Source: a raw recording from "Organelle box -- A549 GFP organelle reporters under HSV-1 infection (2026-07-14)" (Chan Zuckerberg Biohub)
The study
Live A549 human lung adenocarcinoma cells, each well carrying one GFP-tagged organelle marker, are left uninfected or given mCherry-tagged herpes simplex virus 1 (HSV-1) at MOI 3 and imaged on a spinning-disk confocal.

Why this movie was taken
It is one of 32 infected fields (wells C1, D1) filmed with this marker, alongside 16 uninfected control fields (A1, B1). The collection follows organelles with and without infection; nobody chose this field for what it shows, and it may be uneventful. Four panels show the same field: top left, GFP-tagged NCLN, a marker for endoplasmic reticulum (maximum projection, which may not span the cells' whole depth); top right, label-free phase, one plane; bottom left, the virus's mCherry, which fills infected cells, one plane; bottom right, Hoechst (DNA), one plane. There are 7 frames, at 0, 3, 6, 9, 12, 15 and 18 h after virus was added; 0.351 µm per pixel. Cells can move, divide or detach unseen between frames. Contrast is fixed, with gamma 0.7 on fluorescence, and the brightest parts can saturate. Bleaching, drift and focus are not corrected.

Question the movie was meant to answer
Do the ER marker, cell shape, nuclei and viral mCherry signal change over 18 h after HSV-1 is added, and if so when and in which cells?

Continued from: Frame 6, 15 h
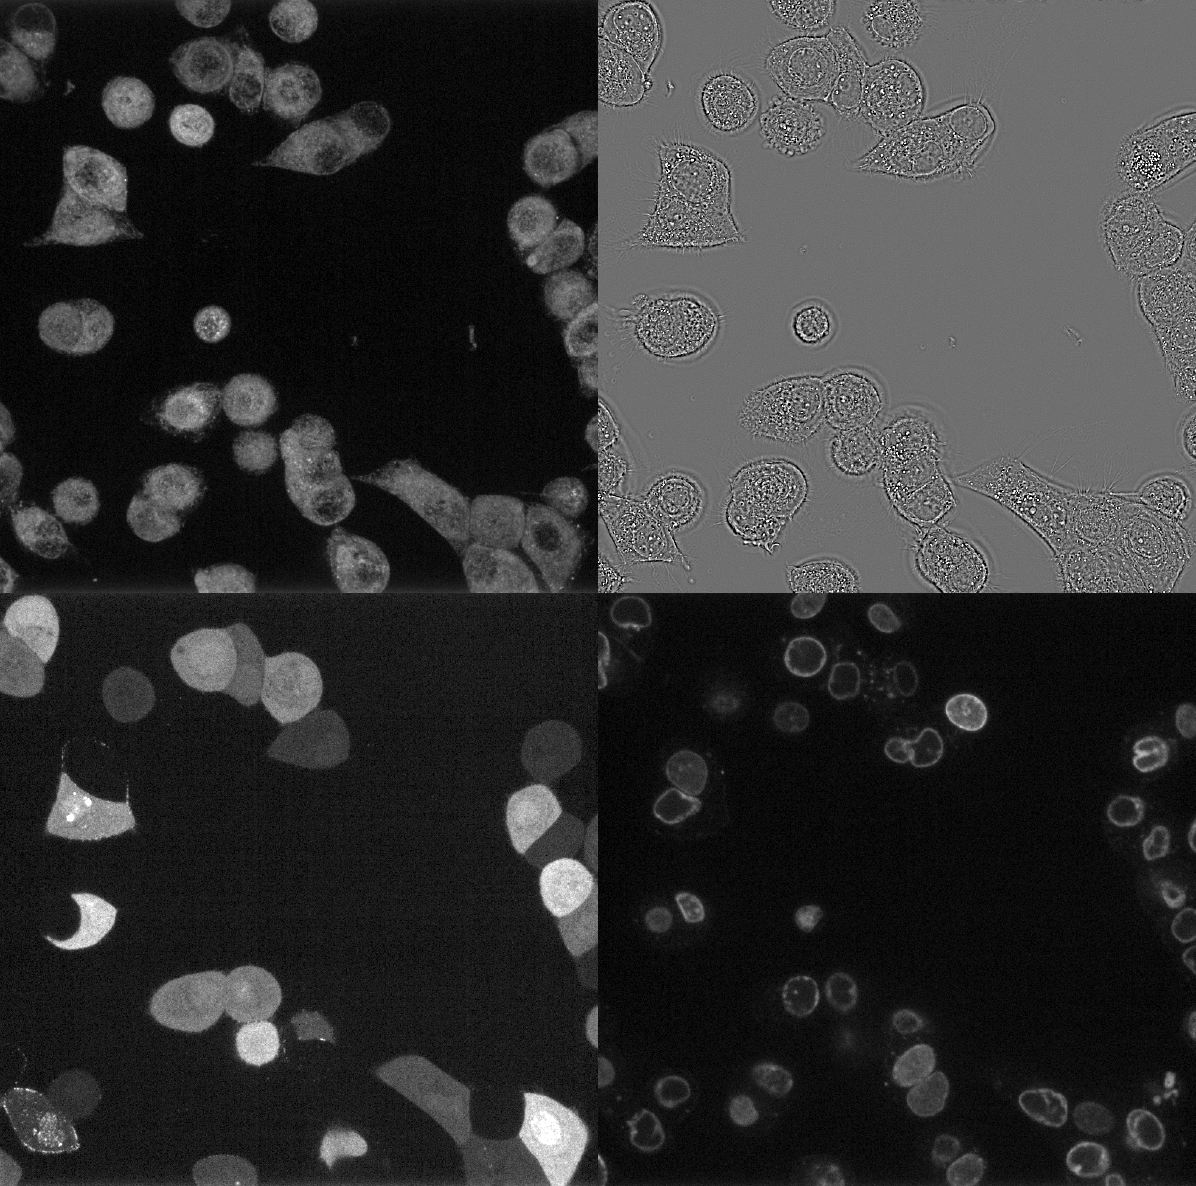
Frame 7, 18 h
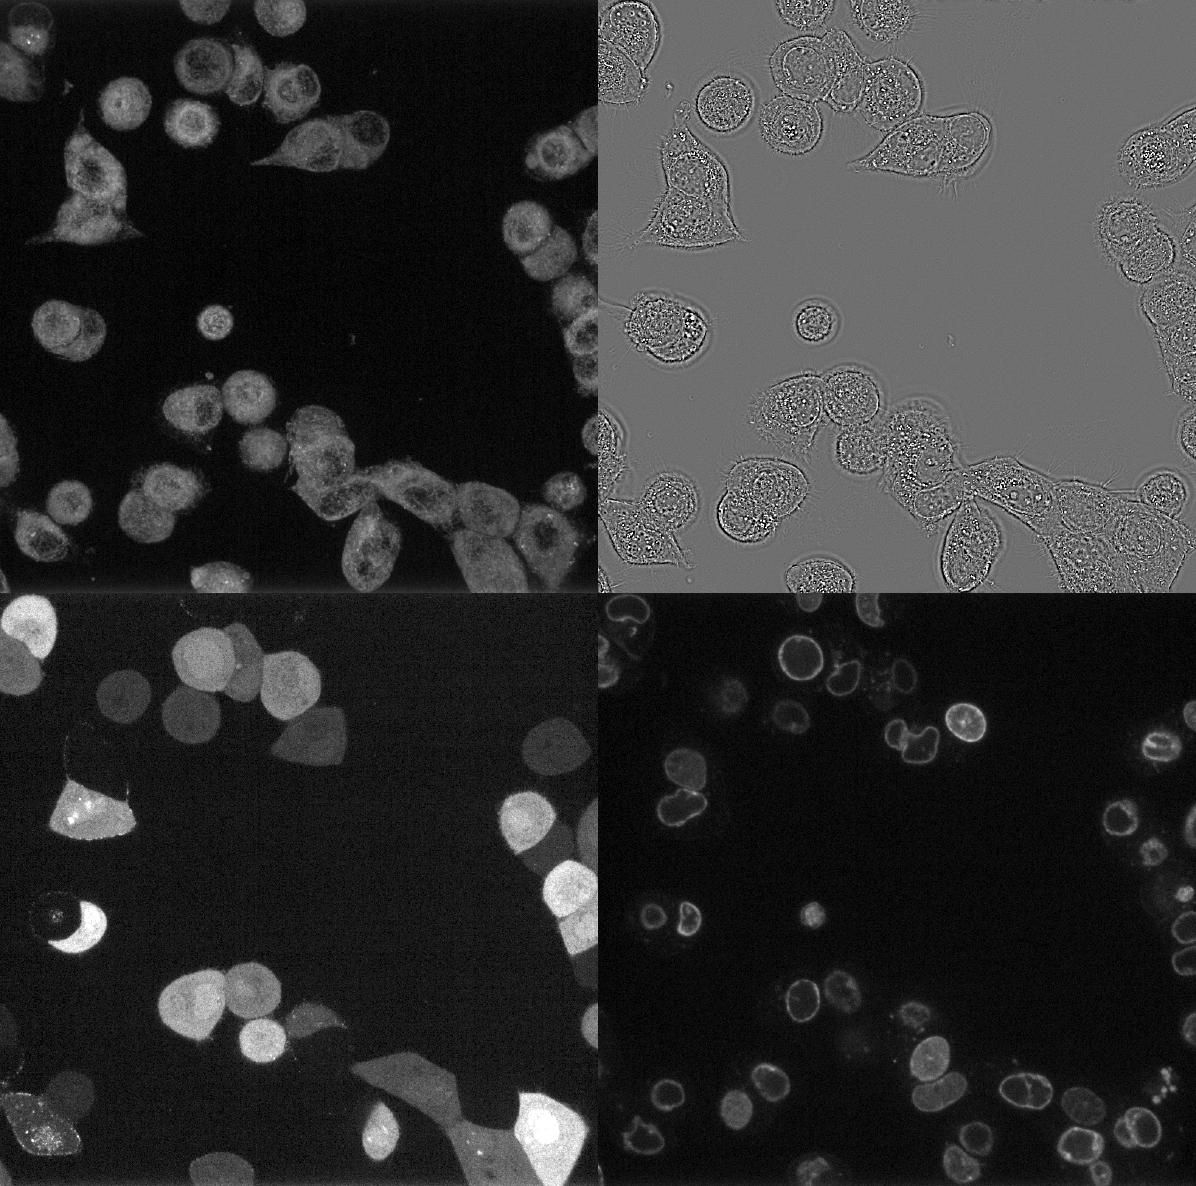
Infection is still reaching detectable expression in new cells at 18 h, and it keeps intensifying in some older ones, such as the left cell of the central chain and a cell in the right-hand chain. The compact NCLN-bright sphere in the upper group has enlarged, smoothed its blebbed border and become uniformly mCherry-positive: it had blebbed for hours before viral expression became detectable.

In the left-hand pair, the formerly negative cell now has mCherry puncta along its border and over its nucleus, whose chromatin has moved to the rim. It resembles the lower-left speckled cell: probably early infection, perhaps from its bright partner, although border puncta alone could be attached virions or debris.

Two cells of the central lower cluster without clear diffuse mCherry keep evenly textured nuclei and have re-spread to rejoin the lower-right island, so their rounding was reversible. NCLN follows these shape changes; individual cells have brighter perinuclear patches, but no consistent ER reorganisation accompanies infection here. NCLN has nevertheless dimmed to about half its 0 h level within cells, against losses of about 20–30% in two uninfected fields. Bleaching alone is therefore unlikely to explain it, but mCherry-positive and mCherry-negative areas are similarly dim.

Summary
HSV-1 replicates and assembles capsids in the host nucleus, and mCherry reports viral expression only once enough has accumulated to detect. At 0 h these A549 cells are mostly spread, with NCLN-labelled ER throughout the cytoplasm and textured nuclei. By 3 h several have retracted, while only one spindle-shaped cell has mCherry barely above background. By 6 h a minority are clearly positive and retraction is at its fastest. By 9 h about twice as many are positive; recruitment and brightening continue to 18 h, when mCherry covers roughly 70% of the NCLN-positive area, probably mixing asynchronous primary infection with spread.

Many positive nuclei become hollow, with Hoechst pushed to the rim or split by septa, as expected if replication compartments displace chromatin (PMC5378911). The spindle-shaped cell shows this sequence best, hollow and barely positive at 3 h and bright by 6 h. Sharp mCherry steps between touching cells give no sign of fusion. Some cells without clear mCherry keep textured nuclei, and two of them re-spread by 18 h. NCLN contracts with the cell bodies, so its rearrangement is mostly a consequence of shape.

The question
Yes for mCherry, nuclei and shape, and partly for the ER marker. mCherry is absent at 0 h, just detectable in one cell at 3 h, clear in a minority at 6 h, then more widespread and generally brighter, though not universal. Nuclei hollow from about 3 h and strongly at 6–18 h, mainly in mCherry-positive cells but sometimes in dim or still-negative ones; two uninfected fields keep textured nuclei. The area covered by NCLN falls from about 48 to 24–28% of this field and also shrinks in two other infected fields, while it grows in both uninfected fields. Contraction therefore goes with exposure to virus at the level of the well, although cell by cell it does not track mCherry and can reverse. NCLN shows no consistent infection-specific reorganisation, but it dims by about half in all three infected fields and only about 20–30% in the uninfected ones. Bleaching explains part at most; reduced expression is possible, but mCherry-positive and mCherry-negative areas are similarly dim here. Projection through rounded cells hides fine ER structure.

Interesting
1. Retraction precedes detectable mCherry in most cells and partly reverses. Its absence from uninfected fields argues against general handling stress. Virion contact, early viral genes or something else in the inoculum could cause it. The timing and the association with virus are clear; the mechanism is not. Compare UV-inactivated virus and virus-free inoculum at short intervals, with actin and ICP4 labelling.

2. The lower-left cell has nuclear puncta at 6 h, cytoplasmic puncta at 9 h and border puncta by 12 h, with little diffuse mCherry. A cell in the left-hand pair shows a similar pattern at 18 h, its chromatin newly at the rim. A central-chain cell is speckled over weak diffuse signal at 12 h but mostly diffuse by 15 h, so puncta may mark an early stage in some cells and persist in others. They could be mCherry carried by assembling particles, perhaps from a variant in the stock, or aggregates; in other work some fluorescent capsid-protein fusions form nuclear aggregates that often lack capsids (PMC3432071). I am confident of the pattern, not its identity. Test with capsid staining, correlative electron microscopy and plaque-purified virus.

3. The upper cell of the upper-left pair keeps textured chromatin to 18 h beside a bright neighbour. It could have escaped infection, be restricting the virus or simply lag. The contrast is clear; resistance is a guess. Test with viral-genome FISH, ICP4 staining and an interferon reporter, and with longer imaging.

